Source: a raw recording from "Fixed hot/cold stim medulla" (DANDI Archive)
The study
The authors image neurons in live larval zebrafish by two-photon microscopy while the water flowing past is warmed and cooled, to ask how medulla neurons represent hot and cold.

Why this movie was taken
It is one of many recordings; planes through the hindbrain were imaged one after another, each during its own run of the same sequence. It was not chosen for what it shows and may be uneventful. Fish 62, 5 days old, nac -/-; Elavl3-H2B:GCaMP6s; plane index 10, aimed at the medulla, possibly including neighbouring regions. Each small spot is a neuronal nucleus, brighter when its neuron is active. One grey panel, 171 frames, each a 6.3 s average, 0-1068 s; 0.893 µm pixels. Averaging hides fast events. Light smoothing, fixed contrast, no motion or bleaching correction; speckle is photon noise, focus may drift, and the view may be rotated or mirrored. Approximate water temperature (°C): 24.7 until 36 s; to 20.6 by 85 s; to 23.9 by 113 s; 142-172 s to 28.1; 201-229 s to 31.1; near 30.8 until 315 s; to 20.7 by 425 s, drifting to 19.3 by 506 s; to 23.8 by 555 s; 635-675 s to 29.9; 763-822 s to 25.8; 880-929 s to 20.5; 977-1016 s to 26.0; 26.8 at the end.

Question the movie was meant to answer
Does fluorescence of nuclei in this plane change with water temperature, and if so which nuclei, when, and during warming, cooling or steady periods?

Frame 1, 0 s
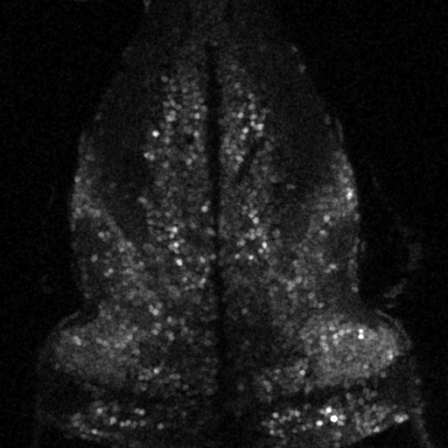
The hindbrain of a 5-day-old zebrafish lies in this plane, with GCaMP6s held in neuronal nuclei so that each spot reports the calcium of one neuron. Medullary cell bodies form paired columns beside the dark midline; the dim lateral zones have few nuclei and are probably neuropil, where axons and dendrites meet. Toward the wider end, dense paired lobes are probably cerebellar granule cells, and the band of nuclei beyond them may be tectum, which would put the tail end of the medulla at the narrow end.

In larval zebrafish, thermal signals from head sensory neurons, including trigeminal ones, reach hindbrain circuits that adjust swimming and turning. Medullary neurons could encode absolute temperature, its rate of change, or the swimming it provokes. Cooling and warming ramps with holds between them can help separate these. Nuclear calcium rises and decays over seconds, so 6.3 s averages suit sustained responses but hide brief bursts.

At about 24.7 °C, before any ramp, most nuclei are dim and a scattered minority is bright, including clusters on both sides of the medullary midline and a few in the cerebellar lobes and the band beyond. These may be tonically active neurons or simply strong expressers; one frame cannot distinguish them, so this is the baseline.

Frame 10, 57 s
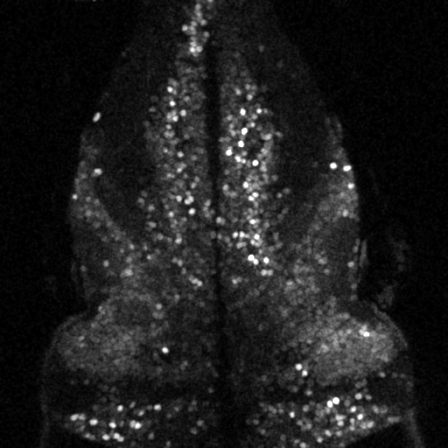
Medullary neurons switch on soon after cooling begins. From 13 to 38 s their nuclei fade, perhaps as a response to scan onset settles. By 50 s, with the ramp 14 s old, many in both columns brighten, and by 57 s, near 23 °C, more join. The column on one side is stronger, while across the midline a tight cluster at the narrow, probably caudal, end goes from almost invisible to bright. The cerebellar lobes do not brighten, so this is selective calcium entry rather than an overall gain in fluorescence. It is not confined to the medulla, though: nuclei in the probable tectal band also climb, by about a third since 31 s.

Cooling-sensitive input could be recruiting these cells, but swimming or turning triggered by the cold would also activate hindbrain and upper spinal neurons, perhaps unequally on the two sides. One ramp cannot separate these, or exclude spontaneous activity.

Different nuclei occupy the plane after 0 s, probably a focus shift, so 13-38 s is a better baseline than the first frame.

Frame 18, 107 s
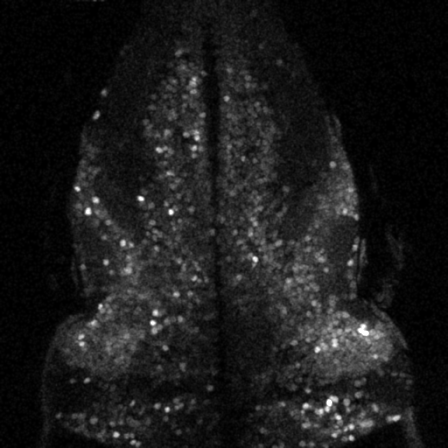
Medullary neurons respond in repeated episodes during cooling, and their activity outlasts the ramp. Both columns and the caudal cluster dip at 63 s, peak at 69 s, dip again at 75 s although cooling continues, then stay bright from 82 to 94 s, past the coldest point and 9 s into rewarming, before dimming at 101-107 s. This on-off course does not follow absolute temperature or a steady cooling rate. Repeated struggles or swims during cold fit better, with hindbrain and spinal neurons recruited together, although an adapting sensory drive remains possible and no behaviour is visible here.

The probable tectal band behaves differently. Its signal climbs through the columns' dips to nearly one and a half times its pre-cooling level at 69-82 s, then sinks as the water warms, as a sustained cold-related drive would. The cerebellar lobes rise more modestly, by some 10-20%, at 75-88 s.

At 107 s, nuclei beside the midline in the weaker column and one at its lateral edge are among the few bright ones, while granule-layer nuclei in one cerebellar lobe stay bright. These might be warming-related, but the lateral one and the cerebellar ones were already bright at 75 s.

Some nuclei probably also leave the focal plane: the pattern of cells and dark gaps changes by 107 s, so the loss of signal may overstate the silencing.

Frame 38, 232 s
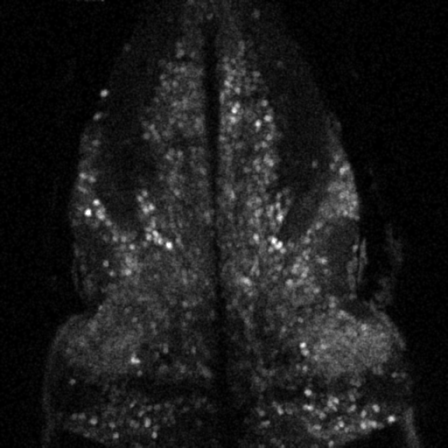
Medullary neurons are now active in hot water, and a mirror-image pair of clusters stands out as a heat-response candidate. Both lie at the lateral edges of the two columns, beside the neuropil, toward the cerebellum. One or two nuclei on the stronger side are bright by 151-182 s, and a few on the other brighten slightly by 188 s near 28 °C. The clear recruitment comes later: both clusters jump at 214 s, near 29.5 °C, relax at 220-226 s, and are strongest at 232 s, near 31 °C. Where followed on the weaker side, dim nuclei already occupied these positions, favouring calcium entry over cells drifting into view.

The column that was stronger in the cold also brightens at 188-195 s and then in the same frames as the clusters, at 214 and 232 s, with a partial fade between. That shared timing points to bouts of swimming or arousal acting on the whole population, on top of any heat drive to the lateral cells. A tilted plane could explain the side bias.

The probable tectal band declines through the warming, the opposite of its change in the cold. The midline and cerebellar nuclei I flagged as possibly warming-related fade by 188 s, weakening that idea, although focus has shifted again.

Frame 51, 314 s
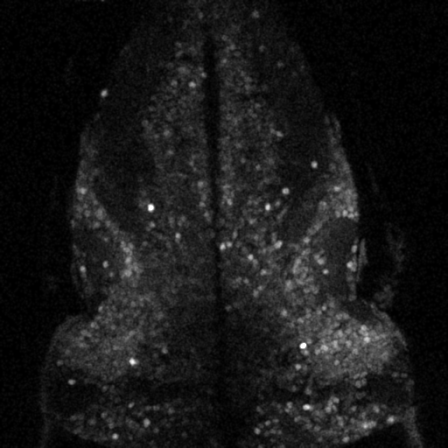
Medullary neurons keep firing in episodes while the water stays near 30.8 °C, with quiet gaps between, so this population does not hold a signal proportional to temperature. After the activity at 232-239 s the columns decline, then brighten again at 264 s, at 283-289 s and at 308 s; between these they are dim at 270-276 s and 302 s, and they fall silent at 314 s. The paired heat candidates wax and wane in the same frames, bright at 264 s, low at 276 s, partly back at 283 s and again at 308 s. Their later peaks are lower than those at 232-239 s.

Recurring bouts of swimming or arousal, superimposed on partial adaptation to heat, fit this better than a single response that switches off. However, other nuclei appear beside the midline and in the lateral neuropil in the quiet frames, so small focus changes, perhaps caused by movement, exaggerate the swings.

One bright nucleus remains within each cluster's territory at 314 s, perhaps from sustained drive or strong expression. Granule-layer nuclei in the cerebellar lobe on the stronger side look sharper, but the lobes as a whole, like the probable tectal band, stay at their dimmest levels so far.

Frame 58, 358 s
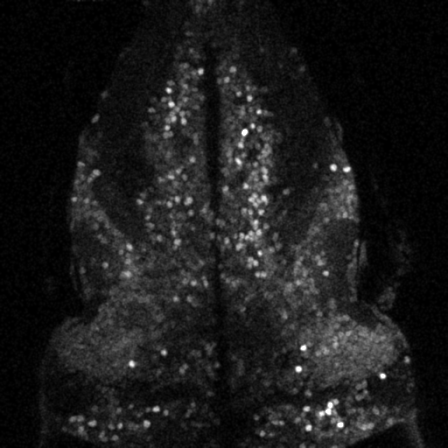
Medullary neurons are recruited again as the water cools, while it is still warm. For the first 24 s or so of the ramp both columns stay quiet. At 346 s, near 28 °C by interpolation, nuclei light up along the stronger column, and by 358 s, near 27 °C, they are brighter, joined by a group at the tail end of the other column and by scattered cells there. The probable upper spinal cluster beyond it, prominent in the first cooling, stays dim. This water is warmer than the starting baseline, so absolute cold cannot be the trigger; falling temperature, or swimming it provokes, fits better. The later start than in the first cooling argues against a simple, fixed-latency response to cooling rate.

Focus probably shifted around 339-346 s, as lone nuclei in the lateral neuropil faded and others appeared at the margin. From 346 s, though, the same nuclei brighten around an unchanged dark gap, supporting real calcium entry. The cerebellar lobes do not brighten, so recruitment is again selective, although the probable tectal band begins a steady climb, up about 30% by 358 s.

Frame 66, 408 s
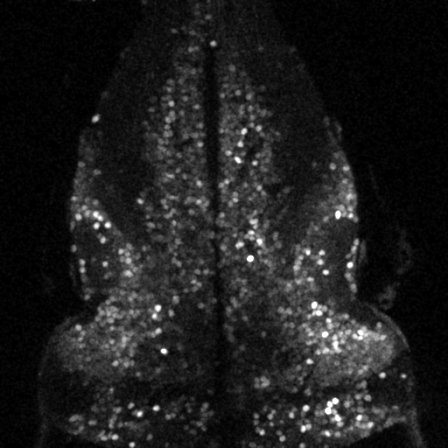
Medullary neurons stay recruited through this ramp, easing off at 371-383 s, near 25 °C by interpolation, and then strengthening at 390-402 s, near 23-24 °C. The pause is shallower than in the first cooling: the columns lose only about a tenth to a fifth of their brightness. The probable upper spinal cluster, by contrast, switches on abruptly at 390 s. Bouts of swimming or struggling on top of a sustained cooling-related drive would produce this. Nuclei around the dark gap in the stronger column stay bright through the pause, making them candidates for that sustained drive.

The system changes near 22-23 °C. Granule-layer nuclei in the cerebellar lobes begin to brighten at 396-402 s, and at 408 s they and cells bordering the lateral dark zones light up on both sides while the columns dim and the caudal cluster goes dark. Granule cells are probably joining the cold response, through sensory or movement-related input, and the probable tectal band, already well above its level in heat, keeps its activity as the columns fall. The caudal cluster lost its signal as abruptly at 75 s. Landmark nuclei near the gap persist, so the plane is not replaced, though a small focus change may sharpen the switch.

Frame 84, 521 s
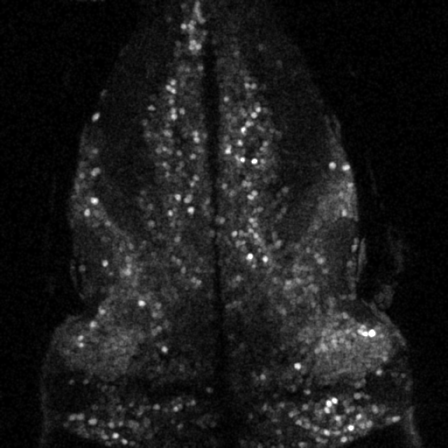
Medullary neurons fire in repeated episodes throughout the steady cold. The columns and the caudal, probably upper spinal, cluster are bright at 421 s, dim toward the tail at 427-446 s, bright again at 452-459 s, dim at 465 s, and bright at 471-484 s and 496-503 s near the coldest water. By 521 s, about 15 s into warming, the columns have begun to dim in place, so falling calcium is likely, while the caudal cluster is still bright. A fast temperature fall is therefore not needed for recruitment; repeated cold-evoked swimming fits the on-off rhythm.

Cerebellar granule cells show a slower course. Both lobes are brightest at 421-440 s, well over half above their level in late heat, remain raised through 509 s across the columns' pauses, and fall back as rewarming begins. The probable tectal band is similarly sustained. This supports a tonic cold-related signal there, separate from the medullary bouts, although a change in the cell pattern around 446-452 s contributes to the first step down.

One nucleus in the stronger column, toward the cerebellum, stays bright throughout, and its neighbours are most active at 427-446 s. It could carry sustained cold drive, though it was also bright before the first cooling, so strong expression is equally possible.

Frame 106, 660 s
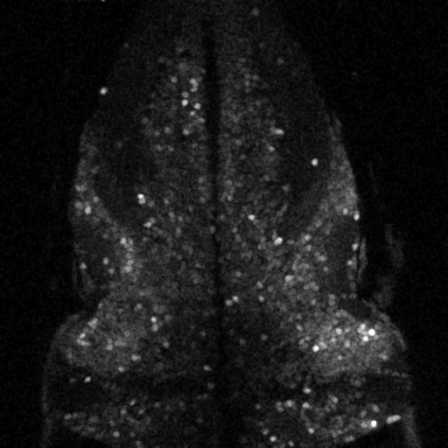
Medullary neurons fire again during rewarming, in a run of separate episodes. After a quiet spell at 528-540 s, nuclei along both columns and the caudal cluster are bright at 547 s, near 23 °C and still warming, most strongly in the column that dominated earlier. Activity eases by 565 s, surges for one frame at 572 s, returns weakly at 591 and 603 s, is low at 609-616 s, and surges broadly again at 622 s, near 25 °C, before fading by 641 s. These later episodes come while temperature barely drifts, so repeated swimming or arousal explains them better than cooling or warming.

The 572 s surge includes both lateral clusters, nearly as bright as in the heat although the water is only 24 °C. Cerebellar cells there match the neighbouring frames better than the hot ones, so a return to the hot-period focus is unlikely. The heat candidates can therefore join a broad motor-like event without heat.

During the next warming the columns are quiet, yet by 660 s near 28 °C a pair of nuclei at the weaker column's lateral edge is bright where dim nuclei sat at 616-635 s. Its counterpart on the stronger side was already active at 578 s, before this ramp. Nuclei beside the midline in the weaker column also light up, as during the first rewarming, but the cell pattern is changing, so focus may contribute.

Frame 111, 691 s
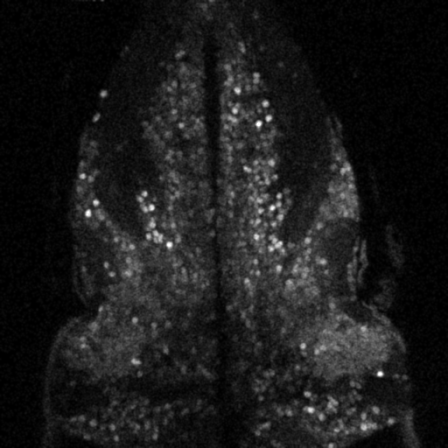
Medullary neurons at the lateral edges of both columns are again active in hot water, so the mirror-image pair repeats its response to heat. A few nuclei in each cluster emerge at 666-672 s, late in the ramp. By 678 s, near 29.9 °C, both form clear arcs beside the neuropil; they hold or ease at 685 s and brighten strongly in place at 691 s, during the hold. Heat-driven input that outlasts the ramp fits, but these cells also lit up in the broad surge at 572 s near 24 °C, so they are not exclusively heat-driven.

The stronger column follows the same steps, with a partial rise at 678 s and a strong one at 691 s while temperature is steady. A drive shared by columns and clusters, probably swimming or arousal, therefore adds to any thermal input.

A focus shift around 672-678 s contributes to the first appearance: the dark gap returns and a lone neuropil nucleus fades. The weaker column's midline nuclei vanish by 672 s with warming still under way, so their warming link remains weak; fading granule-layer spots are similarly ambiguous. The probable tectal band stays dim in the heat.

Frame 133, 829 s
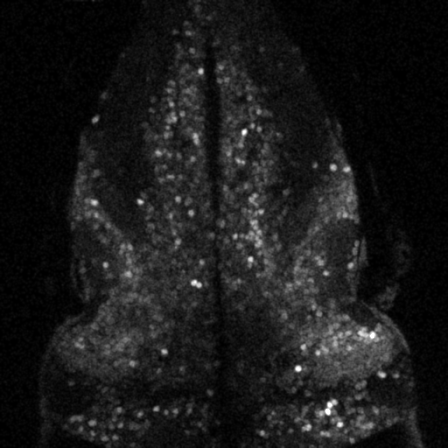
Medullary activity recurs throughout this hot hold, so the heat response does not simply wane. The paired lateral clusters dim by 716-723 s in steady water, but brighten again at 729 s and at 754 s, each time in the same frame as the columns. Peaks fall only modestly, so some adaptation may occur, with repeated swimming or arousal imposing the episodes. At 760 s one nucleus in the weaker side's cluster and a pair in the other stay bright between episodes, which sustained heat drive would explain.

Cooling then recruits the columns quickly. At 773-779 s, only 10-16 s into the ramp and still above 29 °C, both columns light up strongly, more so on the usual side, and the weaker side's lateral cluster joins. The opposite cluster stays dim from 767 s, as loss of heat drive or a focus shift would predict. After a quiet frame at 785 s, moderate activity returns at 798-811 s, near 27 °C, and partly persists at 829 s, after the ramp. Recruitment so far above the starting temperature again excludes absolute cold; a cooling-sensitive input or cooling-evoked swimming fits, though the preceding episodes in steady heat show that temperature change is not required.

The caudal cluster stays dim throughout. Granule-layer nuclei on the stronger side brighten slightly as the water cools.

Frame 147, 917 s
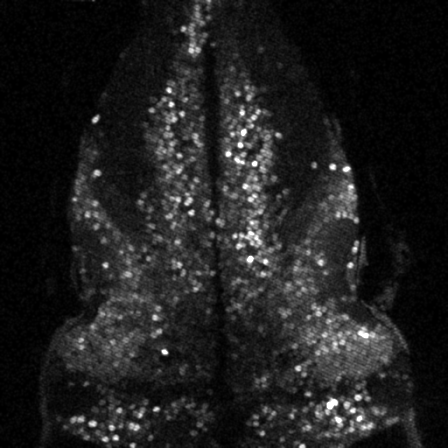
Medullary neurons are driven strongly by this fourth cooling, after a comparatively quiet spell as the water drifts from 25.8 to 24.3 °C. Activity left from the previous ramp subsides by 842 s. At 854-861 s part of the stronger column brightens briefly with no ramp under way, probably spontaneous activity or a swim, and most cells are dim at 867-892 s. Then, at 898 s, 18 s into the ramp and near 23 °C by interpolation, both columns and the caudal cluster switch on within a single frame; after a dip at 911 s they are brighter still at 917 s, near 21.5 °C.

The cerebellar cells at 898 s match those just before it, and landmark nuclei match between 829 and 917 s, so this onset is real calcium entry rather than a change of focus. The two coolings from near 24-25 °C both recruit the population at about 23 °C, within 14-18 s of ramp onset, fitting cold-evoked swimming or cooling-sensitive input.

Nuclei in the probable tectal band start brightening by 892 s and climb steadily, without the medullary dip, so the response extends beyond the medulla. The cerebellar lobes follow later, rising slowly from 905 s; some of their nuclei were already bright in the lull.

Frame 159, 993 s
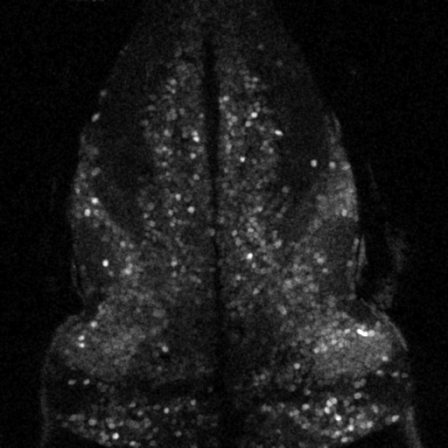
Medullary neurons sustain this cold response through the cold period and let it fall as rewarming begins. Both columns and the caudal cluster stay active, with brief dips at 949 s and 961-968 s, and return at 974 s to as strong a level as any so far, some 45 s after the ramp ended. Activity weakens at 980-986 s, just after the water starts to warm, and is low by 993 s, near 21 °C. This fits lasting cold drive with bouts riding on it, though prolonged swimming would look similar.

The cerebellar lobes and the probable tectal band are raised more steadily. Across 930-980 s the lobes are roughly a quarter to a third brighter than in the preceding lull, and the tectal band about 60% brighter, and neither follows each medullary dip; both fall back by 993 s. This is the second prolonged cold period in which granule cells brighten, which supports a sustained cold-related signal there, whether sensory or tied to behavioural state.

The stronger column's most prominent nucleus, toward the cerebellum, stays bright until 980 s and dims by 993 s, which suits a cold signal. However, the gap blurs, the caudal cluster vanishes and lateral nuclei dim at 993 s, so a focus shift may exaggerate the drop.

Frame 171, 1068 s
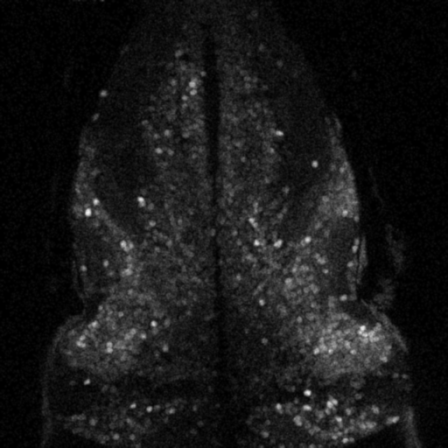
Medullary neurons stay quiet through the rest of the rewarming, then fire in two broad episodes. At 1037 s, near 26 °C, nuclei along the stronger column brighten, with a weaker response in the caudal cluster; after a quiet frame at 1043 s, both columns and the cluster are strongly active at 1049-1055 s, and by 1062-1068 s nearly all are dim. The water was cooling slightly, from 26.4 to 25.3 °C between 1032 and 1056 s, and warmed again as activity stopped. A cooling-sensitive input is therefore possible, but so is a pair of swims or struggles, since similar episodes occurred in steady water. Granule-layer spots fade at 1049-1055 s and return, so small focus jumps, perhaps with movement, may exaggerate onset and loss.

Small groups at the columns' lateral edges, in heat-candidate territory, behave differently. One nucleus on the weaker side appears at 1005 s, near 24 °C, and persists into the hold; opposite it, another brightens at 1005 and 1043 s. Warming-related drive is plausible, but a hot-only threshold is less so.

Across the recording, then, temperature modulates this plane in two ways: the medullary columns fire in episodes that are strongest in cold but occur at every temperature, while the probable tectal band and cerebellar granule cells brighten more steadily in cold.

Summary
Thermal signals from head sensory neurons are known from other work to reach hindbrain circuits that adjust swimming, and some larval zebrafish neurons combine temperature with behaviour [PMC12151342]. Here H2B-GCaMP6s reports calcium in medullary nuclei, mostly in columns beside the midline, with cerebellar lobes and a probable tectal band. The columns fire in short episodes, one side more strongly. In cold they recur for a minute or more (50-94 s, 346-402 s, 421-521 s, 898-980 s), often with a caudal, probably upper spinal, cluster. Episodes also come in rewarming (547 s), near-steady water at 24-25 °C (572, 622 s), steady heat (264, 308, 729, 754 s), early cooling from heat (773-779 s) and slight cooling near 26 °C (1037, 1049-1055 s). Paired clusters at the columns' lateral edges brighten in both hot periods (214-308 s and 678-754 s), in step with the columns. The tectal band and the cerebellar lobes instead rise and fall more slowly, brightest in cold. Column episodes probably reflect swimming, struggling or arousal on top of thermal drive. Behaviour was not visible, and focus shifted repeatedly.

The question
Yes, but not as a simple readout in the medulla. The clearest temperature-related signals are cold ones outside it. The probable tectal band brightens in every cold period (about 60% brighter below 21 °C than above 29 °C), and the cerebellar lobes brighten by about a third to a half over the same range, mostly below 23 °C. The columns brighten in all four main coolings (50, 346, 773, 898 s), 10-31 s after each starts, but also in steady cold, rewarming and steady heat. The best heat candidates are the lateral clusters, active through both hot holds in episodes, yet they also join a broad surge at 24 °C (572 s). Focus limits this: cells in the two hot periods match each other, as do those in the cold ones, and the brain shifts slightly whenever the water warms or cools, as it does in other fish of this dataset. Cerebellar brightening in cold recurs in three other fish, which makes it harder to blame on one plane. Traces after motion correction, with behaviour, are needed.

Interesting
1. Granule cells and the probable tectum hold a slow cold signal while the medullary columns pulse on and off. The pulses may be motor and the slow signal sensory or a state. Confidence is moderate for the difference in time course, low for its meaning. Compare swimming and paralysed fish during long cold holds.

2. Cooling recruits the columns after a fall of only about 1-3 °C, whether from heat (near 28-29.6 °C at 346 and 773 s) or from 24-25 °C (near 23 °C at 50 and 898 s). The circuit may judge temperature relative to recent experience. Confidence is low, given few ramps and episodes in steady water. Randomise starting temperatures and ramp rates, with fictive-swim recordings.

3. The lateral clusters form a mirror-image pair beside the neuropil. They could combine heat input with a motor or arousal signal. Confidence is moderate for the paired pattern, low for that role. Track them in volumes, silence trigeminal input, then ablate the clusters and test heat-evoked swimming.

4. One column is more active in every broad episode, and the caudal cluster on the opposite side joins in cool and temperate water but not in heat. This could reflect biased turning or crossed motor recruitment. Confidence is low to moderate, because a tilted or shifting plane could look the same. Image volumes with tail tracking, and repeat after rotating the fish.

